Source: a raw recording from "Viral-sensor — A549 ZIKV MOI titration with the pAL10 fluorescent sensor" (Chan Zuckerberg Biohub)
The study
Live A549 human lung adenocarcinoma cells carrying a fluorescent Zika-virus sensor were filmed on a Dragonfly confocal in an uninfected well and in wells given Zika virus at MOI 0.2, 1 or 5 (16 fields each), as part of a viral-sensor timelapse collection.

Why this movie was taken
It is one field of the MOI 1 well, not chosen for what it shows. Left: pAL10 fluorescence (white). Right: label-free phase of the same field, one plane. From general knowledge, not the record, such sensors are anchored in the endoplasmic reticulum and move into the nucleus once cut by the viral protease. There are 100 frames, 30 min apart, from 0 to 49.5 h after the first frame; time since infection is not recorded. Scale 0.412 µm per pixel. Fluorescence is a projection that may not span the cells' whole depth, reduced in size, at fixed contrast with gamma 0.7; bright parts can saturate. Bleaching, drift and focus are uncorrected. Fields of one well may overlap, so they are not independent replicates. Machine-predicted channels are not shown.

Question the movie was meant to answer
Does the sensor's brightness or location in the cells change over the recording at MOI 1, in which cells and when, and does the cells' appearance in phase change?

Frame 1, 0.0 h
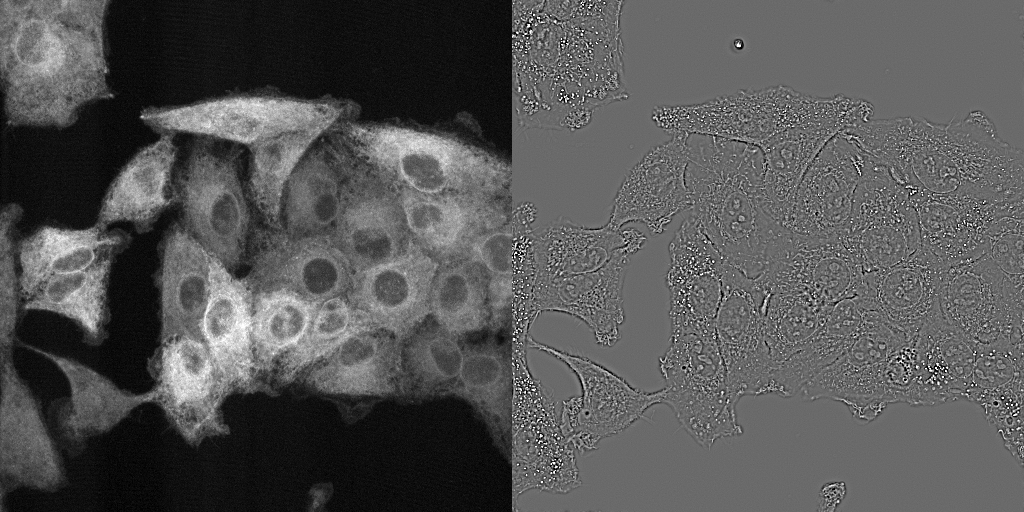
These A549 cells, epithelial-like lung carcinoma cells, carry pAL10, a sensor that is probably tethered in the ER membrane. In sensors of this type, Zika's NS2B-NS3 protease, made when the viral polyprotein is translated at the ER, cuts the tether and frees the fluorescent part to enter the nucleus. Nuclear signal would therefore report viral protein synthesis and protease activity inside a cell, not virus entry. At MOI 1, Poisson statistics predict that about a third of cells escape the first round of infection, so cells could respond at different times.

For now the sensor looks largely uncut. It fills a fine cytoplasmic meshwork and outlines many nuclei, as expected because the nuclear envelope is continuous with the ER, while most nuclei stay darker than their cytoplasm. Neighbouring cells differ severalfold in brightness, probably through unequal sensor expression, so each cell is best judged by its nucleus-to-cytoplasm ratio. A few bright cells show mottled signal over the nucleus; this could be ER above or below it in the projection, or a little free sensor.

In phase, the cells are flat and spread in islands with ruffled free edges, clear nucleoli and many cytoplasmic granules. I see no widespread rounding or detachment, so overt cytopathic damage has not begun.

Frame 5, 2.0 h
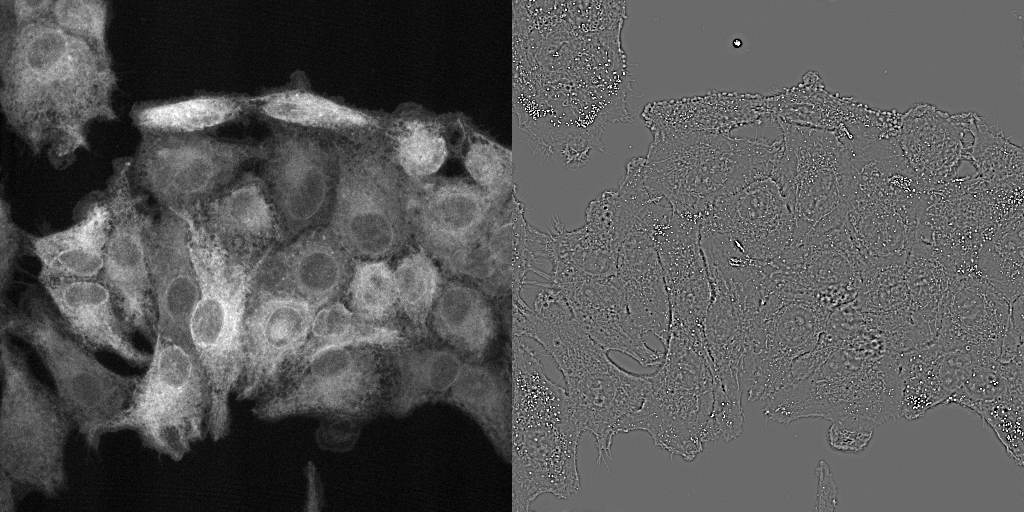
The cells are still cycling and migrating, with no convincing protease response yet. Three divide: the long cell on the island's upper edge is rounded on retraction fibres at 1.0 h and is two daughters by 1.5 h. A cell in the island's interior shows a dark, sensor-free centre at 0.5 h, probably chromosomes and spindle excluding ER, and has become a pair by 1.0 h. A third, on the upper right edge, rounds at 1.5 h and is two by 2.0 h. Rounding here is therefore mitotic, not cytopathic.

The daughters look bright mainly because the same ER is packed into compact, thicker cells, so their filled-in look is weak evidence of cleavage; they need time to respread.

Meanwhile, cells on the left extend ruffled lamellipodia and largely close the gap to the island. Several nuclei look less dark than at the start, but they remain rimmed and mostly no brighter than their cytoplasm; changing cell height or focus could explain this.

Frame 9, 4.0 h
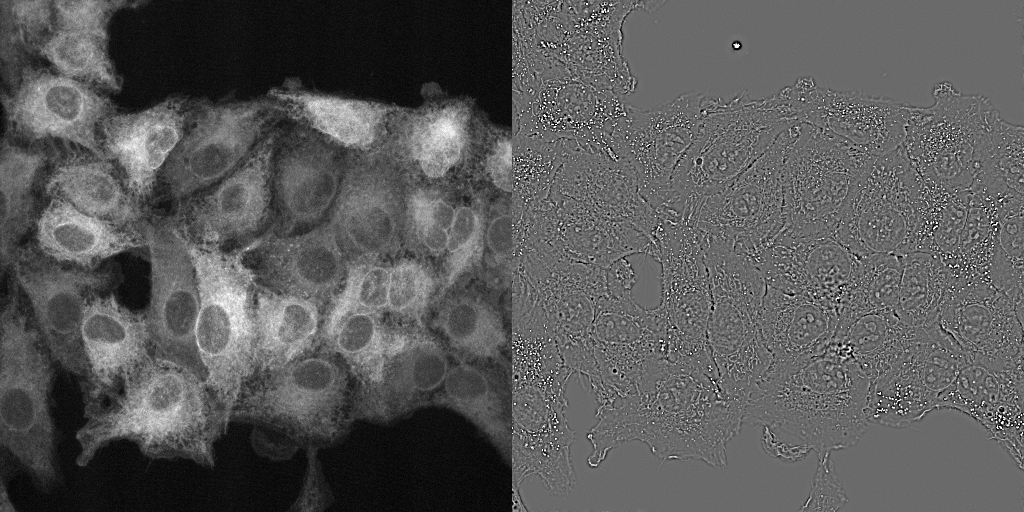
The sensor still appears ER-bound, and the new evidence comes from cells leaving mitosis. Earlier daughters have respread, and the interior pair and the left daughter on the upper edge now show rimmed nuclei darker than their cytoplasm. Their filled-in look after division was therefore mostly cell thickness, not cleavage. The less-dark nuclei I noted at 2.0 h are mostly dark again, which favours height or focus too.

Two more cells divide. One on the right has a sensor-free centre at 2.5 h and is a pair by 3.0 h. One at the upper left rounds on retraction fibres at 3.0 h and is two by 3.5 h; its lower daughter has a clear, dark nucleus by 4.0 h. The upper-edge daughter's nucleus is lobed, possibly from uneven chromosome segregation, common in cancer lines, rather than infection.

The left-hand cells keep migrating: two bright neighbours part, opening a hole, while others move up and join the upper-left group. I see no cytopathic change.

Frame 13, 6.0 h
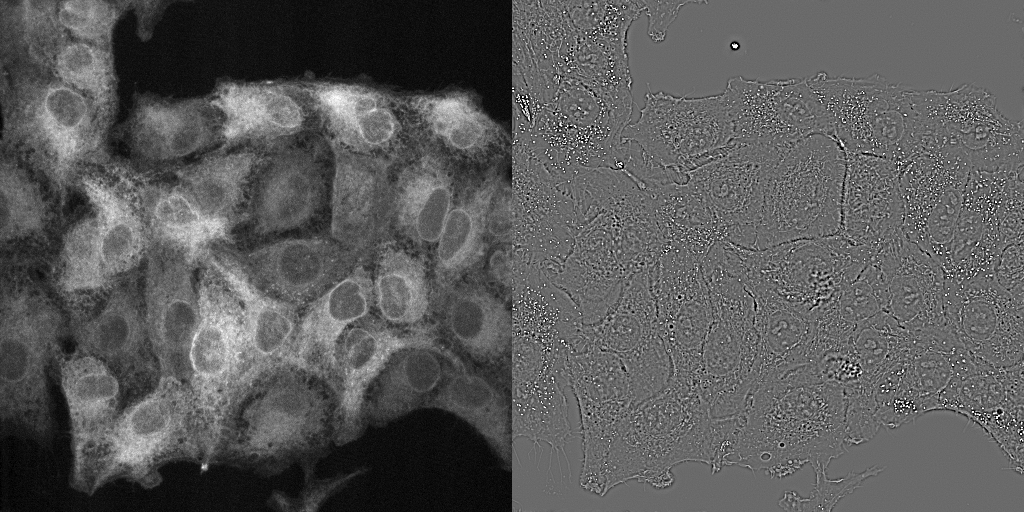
The sensor still appears ER-bound: most identifiable nuclei remain rimmed and darker than their cytoplasm, so I see no convincing sign of protease cleavage. The bright cells along the upper edge are informative. Those that looked filled-in at 4.0 h have slid along the edge, and by 6.0 h distinct nuclear envelopes stand out, as expected if cell thickness had masked the nuclei.

Migration dominates this interval, and I see no clear division. Spreading cells on the left close the earlier hole by 5.0 h, while a smaller one opens nearby and largely closes by 6.0 h. A bright cell with a sharply lobed nucleus crawls from near the upper edge into the interior, its nucleus still outlined and darker than the surrounding ER.

The nuclei of a few dim cells, including a broad one at the lower edge, are less distinct at 6.0 h. That cell's nucleus was still discernible at 5.5 h, so ER overlap or focus is as plausible as early release. Phase shows active edges and intact, spread cells, without cytopathic change.

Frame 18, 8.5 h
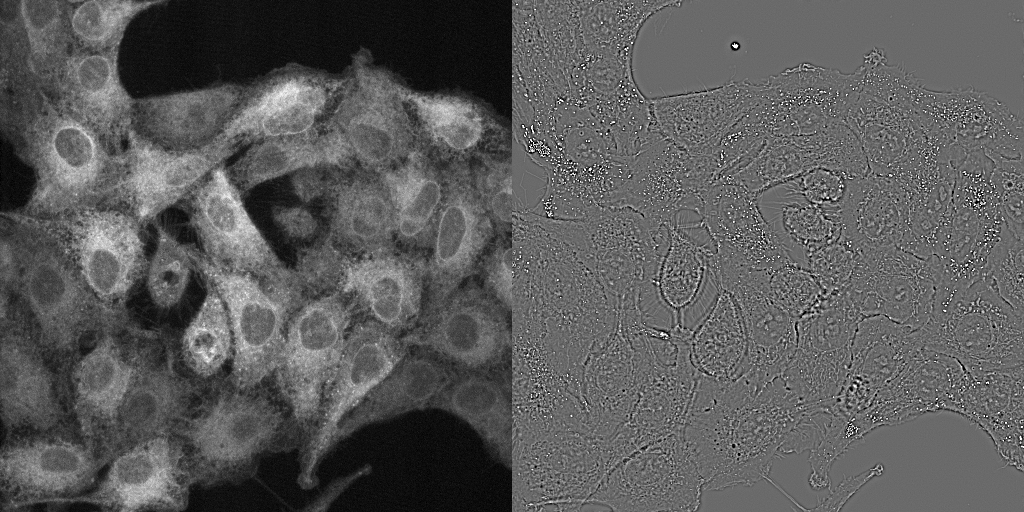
A burst of cell rounding runs through the interior, probably mostly mitosis, while the sensor elsewhere stays ER-bound. A dim cell near the right rounds at 6.5 h and is two daughters by 7.0 h. By 8.0 h they have respread with darker nuclei, so division again explains their filled-in look.

The large dim interior cell and the one just below it round at 8.0 h, the lower with a sensor-free centre. By 8.5 h the large one has given way to two compact bodies, probably daughters; the lower has probably divided too, though less clearly.

At 8.5 h two neighbours to their left have abruptly contracted, opening gaps crossed by retraction fibres. Small dark centres within their ER suggest condensed chromosomes, but their tapered shapes and bright internal specks leave early death possible. Division or continued shrinkage will decide.

Meanwhile, migrating cells fill the lower-left space and join the upper-left group to the island. Most other nuclei remain rimmed and dark, so I see no convincing cleavage.

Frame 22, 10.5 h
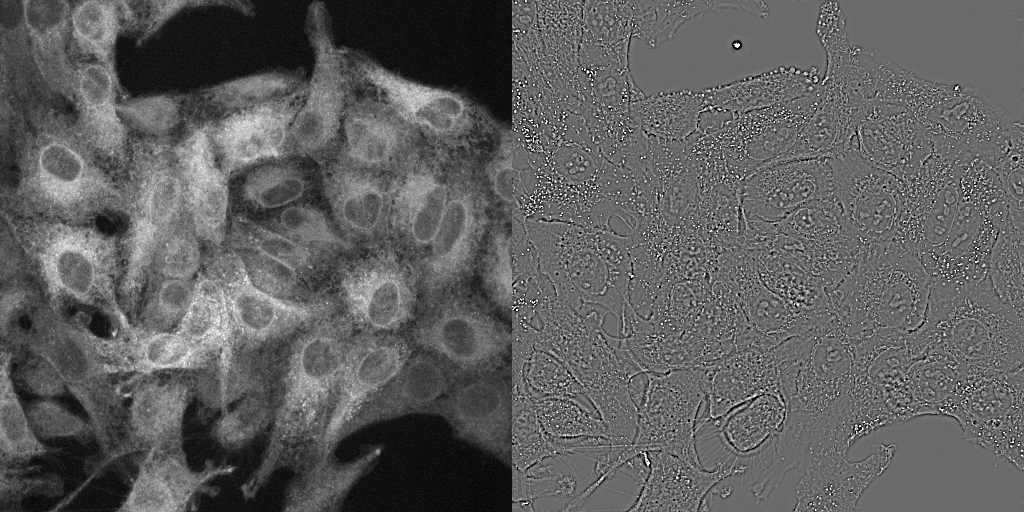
The mitotic wave continues, and it settles the question left at 8.5 h: the two contracted neighbours were dividing, not dying. By 9.0 h each has become two compact daughters, one pair dim and one bright. The large interior cell and the one below it have likewise given four bodies, so the lower cell did divide.

The broad dim cell on the upper edge follows, rounding at 9.0 h with a sensor-free centre, splitting by 9.5 h and respreading by 10.0 h. A lower-left cell rounds at 10.0 h and is probably two by 10.5 h, when another below the bright daughters has rounded, probably for mitosis.

Several respreading daughters regain rimmed nuclei, the upper interior one clearly dark, so the sensor still appears ER-bound. One bright cell near the upper edge loses its crisp nuclear outline at 10.5 h, but overlap or thickness could explain that. Neighbours migrate into the vacated space, and an edge cell sends a long protrusion outward. I see no cytopathic change.

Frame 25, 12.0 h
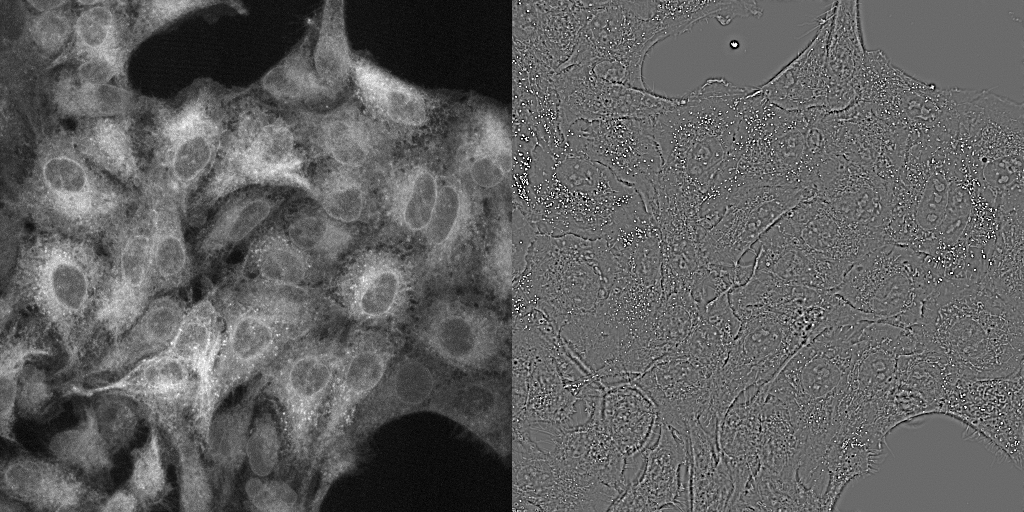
The bright daughters born near 9.0 h still hold the sensor in the ER as they re-establish a migratory shape. One draws out a long process toward the lower left by 11.5 h and the other stretches a thin tail behind it, yet both nuclei stay rimmed. Their mottled interiors probably reflect ER above or below the nucleus.

Mitosis continues along the lower part of the island. The cell rounded at 10.5 h is probably two compact bodies by 11.0 h, lying side by side at 12.0 h. Another lower cell rounds fully at 11.0 h and has probably split by 11.5 h.

At the upper edge, the daughters of the broad dim cell separate, one moving against the tall protruding cell, so brighter cells now line the margin. The bright cell that lost its nuclear outline there contracts, then respreads; overlap still hampers reading its nucleus. One dim, elongated interior daughter has a nucleus nearly as bright as its cytoplasm, but its thin, sparse ER could explain that. I see no convincing cleavage or cytopathic change.

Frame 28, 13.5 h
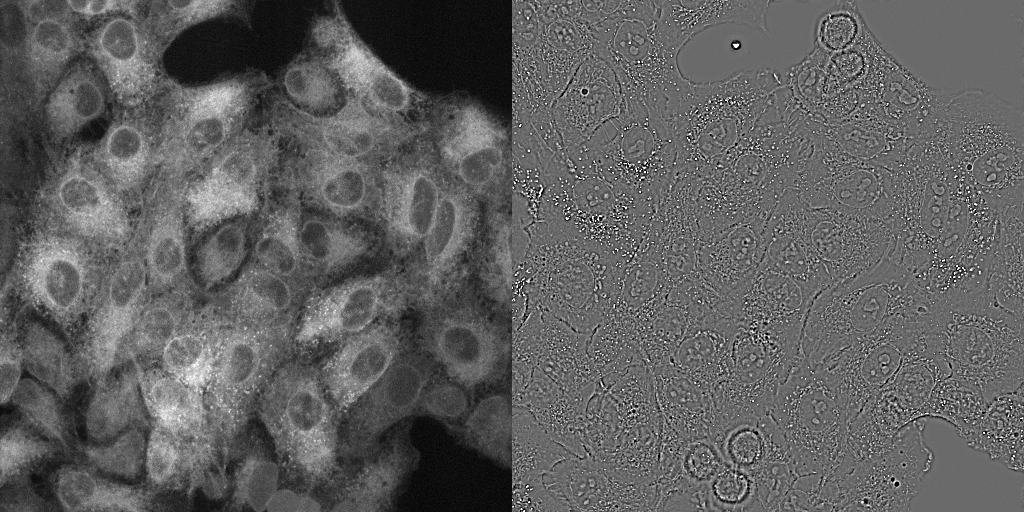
The interior cells supply the clearest evidence that the sensor is still ER-bound, because two doubtful nuclei resolve. The dim, elongated daughter broadens, and by 12.5 h its nucleus is clearly darker than its cytoplasm; the earlier similarity probably came from ER overlap or focus, not protease release. The bright cell near the upper edge that I could not read keeps its ER packed to one side of a nucleus that is rimmed at 12.5 h and dimmer than that ER through 13.5 h.

Proliferation continues. The tall protruding cell on the upper edge contracts at 13.0 h and is two compact bodies by 13.5 h. At the bottom, a cell rounded at 12.5 h is probably two by 13.0 h, when a neighbour also rounds, giving the trio at 13.5 h. A dim lower-right cell rounds at 12.5 h and has probably divided. Below centre-left, the bright daughter retracts its long process, and the gaps there largely close. I see no cytopathic change.

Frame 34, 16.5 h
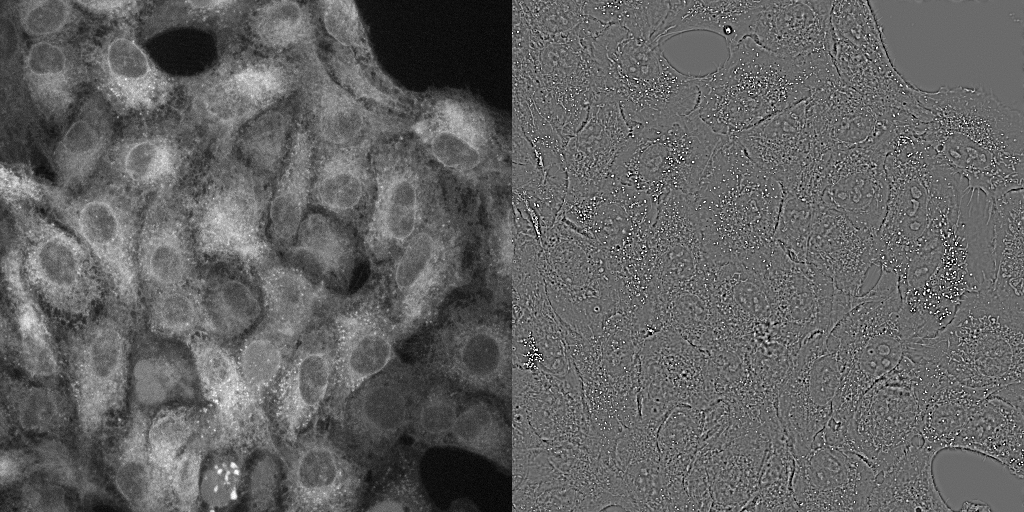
The first plausible protease responses appear in a few dim cells low in the island, while most neighbours keep the sensor in the ER. A cell at the lower edge, carrying intensely bright clumps, already has a nuclear area about four times brighter than its dark cytoplasm at 15.0 h, and a dim cell beside it is filled about twofold. Just left of the bright lower cluster, a nucleus that was indistinct at 14.0 h fills in by 15.5 h, and by 16.0-16.5 h it is sharply bounded, notched and brighter than its surroundings. This fits progressive cleavage by NS2B-NS3, with freed sensor accumulating in the nucleus. It persists as the cell spreads, so thickness is a weaker explanation. I call this cell the first responder, because its conversion is the first that can be watched from the start.

To its right, a nucleus that was darker at 13.5 h is about as bright as its cytoplasm from 15.5 h, but bright overlapping ER makes this uncertain.

The bright clumps lie over the filled nucleus of the lower-edge cell. They are possibly aggregated sensor, lysosomal material or engulfed debris, and are not themselves nuclear release.

The upper-edge and bottom daughters respread quickly, and I see no clear new division or widespread cytopathic change.

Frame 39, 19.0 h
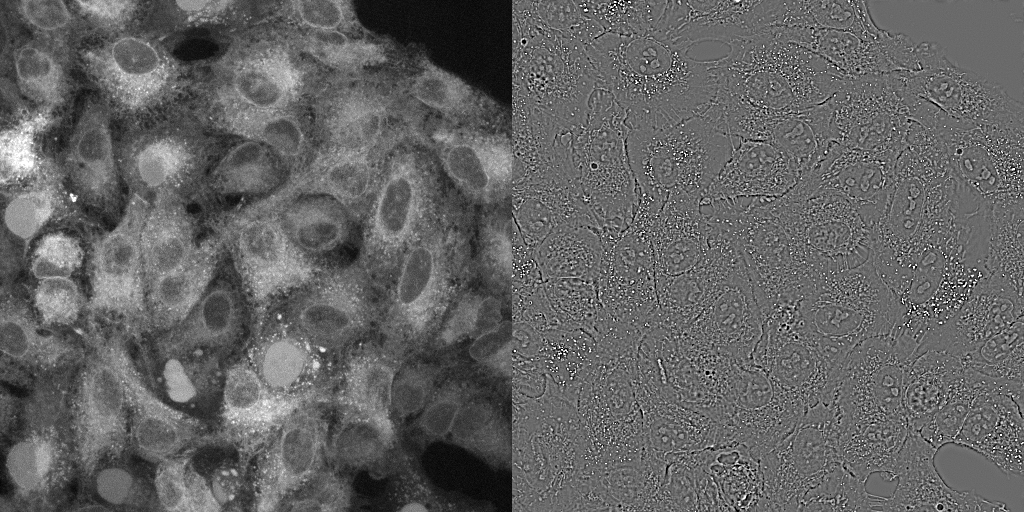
The virus response now spreads to several cells, consistent with NS2B-NS3 freeing the sensor for nuclear import. The first responder keeps its notched nucleus, which brightens against a dimming cytoplasm. The nucleus to its right, uncertain at 16.5 h, is clearly brighter than its surroundings by 18.5-19.0 h, so it was probably an early conversion. A cell at the left edge fills its nucleus between about 17.0 and 18.5 h, and the bright cell above the interior loses its dark nucleus between 18.0 and 19.0 h. Others at the lower left and bottom now have filled nuclei. The staggered onset probably reflects differences in infection time or viral replication.

The clump-bearing cell at the bottom gives the first sign of injury: from 18.5 h its phase texture turns coarse, with vacuole-like compartments, while its nucleus stays filled beneath the clumps and its cytoplasm stays very dark.

Many neighbours keep rimmed, dark nuclei, arguing against bleaching or focus. A bright left-hand cell contracts at 17.5 h, divides by 18.0 h, and its daughters show dark nuclei by 19.0 h; a dim lower-right cell also divides. Phase shows no widespread cytopathic change.

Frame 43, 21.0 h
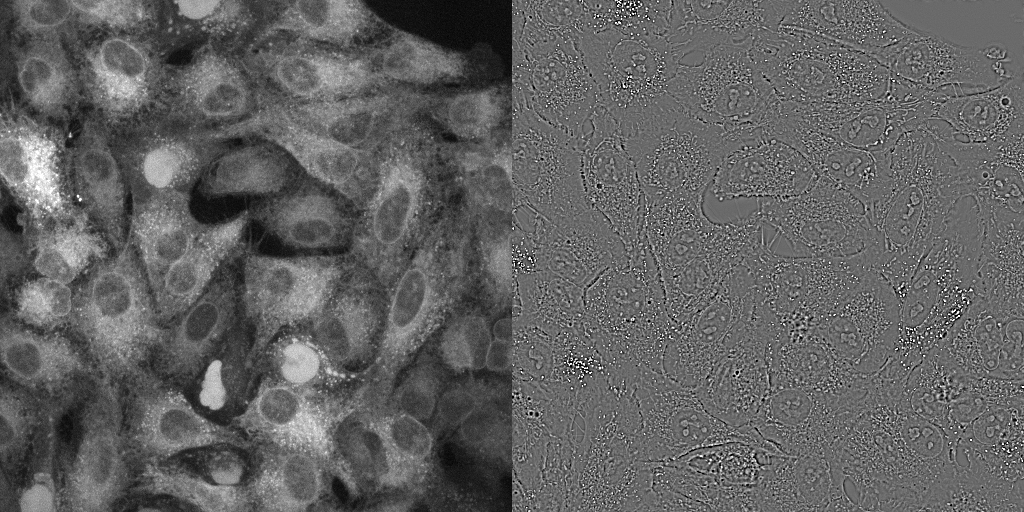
The response consolidates in cells that had already switched, and I see no convincing new conversion. The first responder keeps freed sensor concentrated in its nucleus, which narrows and becomes more lobed as its cytoplasm dims, consistent with continued cleavage and import. Small bright bodies beside that nucleus at 19.0 h mostly fade; they could be micronuclei or vesicles. Its converted neighbour stays bright but has a smaller nuclear profile by 21.0 h, perhaps from changing cell shape or early stress. The bright interior-top cell also stays filled. The converted cell at the left edge migrates out of view, so its disappearance is not signal loss.

The clump-bearing cell at the bottom narrows into a coarsely textured spindle. Its clumps thin out and an oval, smoothly filled nucleus stands clear of a dark cytoplasm, so injury is now seen in a converted cell; crowding could contribute to its shape.

The recently divided left-hand daughters respread with rimmed nuclei clearly dimmer than their ER, so sensor release remains cell-specific. Two dim interior cells pull away from their neighbours, opening gaps crossed by retraction fibres, yet both stay spread. Widespread cytopathic change is still absent.

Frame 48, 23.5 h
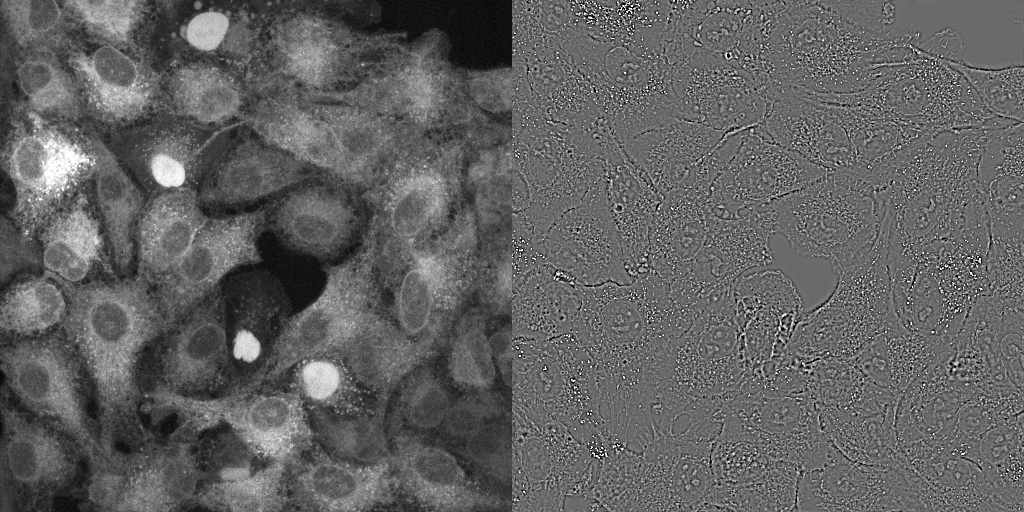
Among cells that have already responded, cleaved sensor becomes still more concentrated in the nucleus, and the first responder now joins the clump-bearing cell in showing cytopathic-like change. Its elongated nucleus compacts into a short, bilobed body by 23.5 h, its cytoplasm stays very dim, and from 23.0 h its phase texture becomes coarse with vacuole-like compartments. In other Zika infections, extensive ER-derived vacuoles form before a paraptosis-like death (PMC6971992), so virus-driven injury is plausible, though early death is possible.

To its right, the converted neighbour's nucleus is deeply indented at 21.5-22.5 h, then rounded and brighter by 23.0 h. A perinuclear ER mass or vacuole may have pressed on it. The bright interior-top nucleus also shrinks and brightens, and the converted nucleus at the top edge stands out more strongly.

The clump-bearing bottom cell broadens from its spindle, and its clumps are largely gone. It keeps a filled nucleus, pressed to one side, and a coarse, vacuole-like texture, so it remains injured rather than recovered. I see no convincing new conversion: most neighbours keep rimmed, darker nuclei and migrate, shifting the interior gap toward the first responder.

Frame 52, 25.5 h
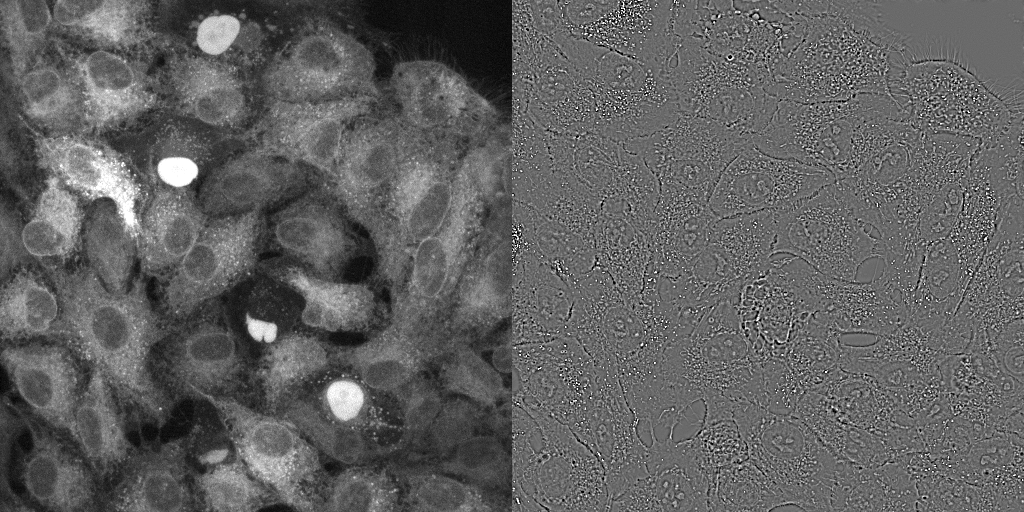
The converted cells keep cleaved sensor in their nuclei while an uncut neighbour divides beside them. The cell between the first responder and its converted neighbour contracts on retraction fibres at 24.0 h with a dark, sensor-free centre, and by 24.5 h is two compact bodies on either side of a widened gap. By 25.5 h both have respread, and one reaches back toward the first responder, largely refilling the space.

The first responder's injury advances. Its body rounds up, keeping the coarse, vacuole-like phase texture, and its nucleus becomes angular and deeply notched from 24.5 h. Vacuoles or a remodelled perinuclear ER mass could be denting it, although early death remains possible; it has not detached. The converted bottom cell that once carried bright clumps keeps its own coarse texture, dim cytoplasm and small crescent nucleus at 25.5 h, so vacuolation has already lasted about seven hours there without loss of nuclear sensor.

The interior-top nucleus flattens but stays intensely bright. I see no convincing new conversion: the bright left-hand cell draws out a tail, its nucleus still dimmer than its ER.

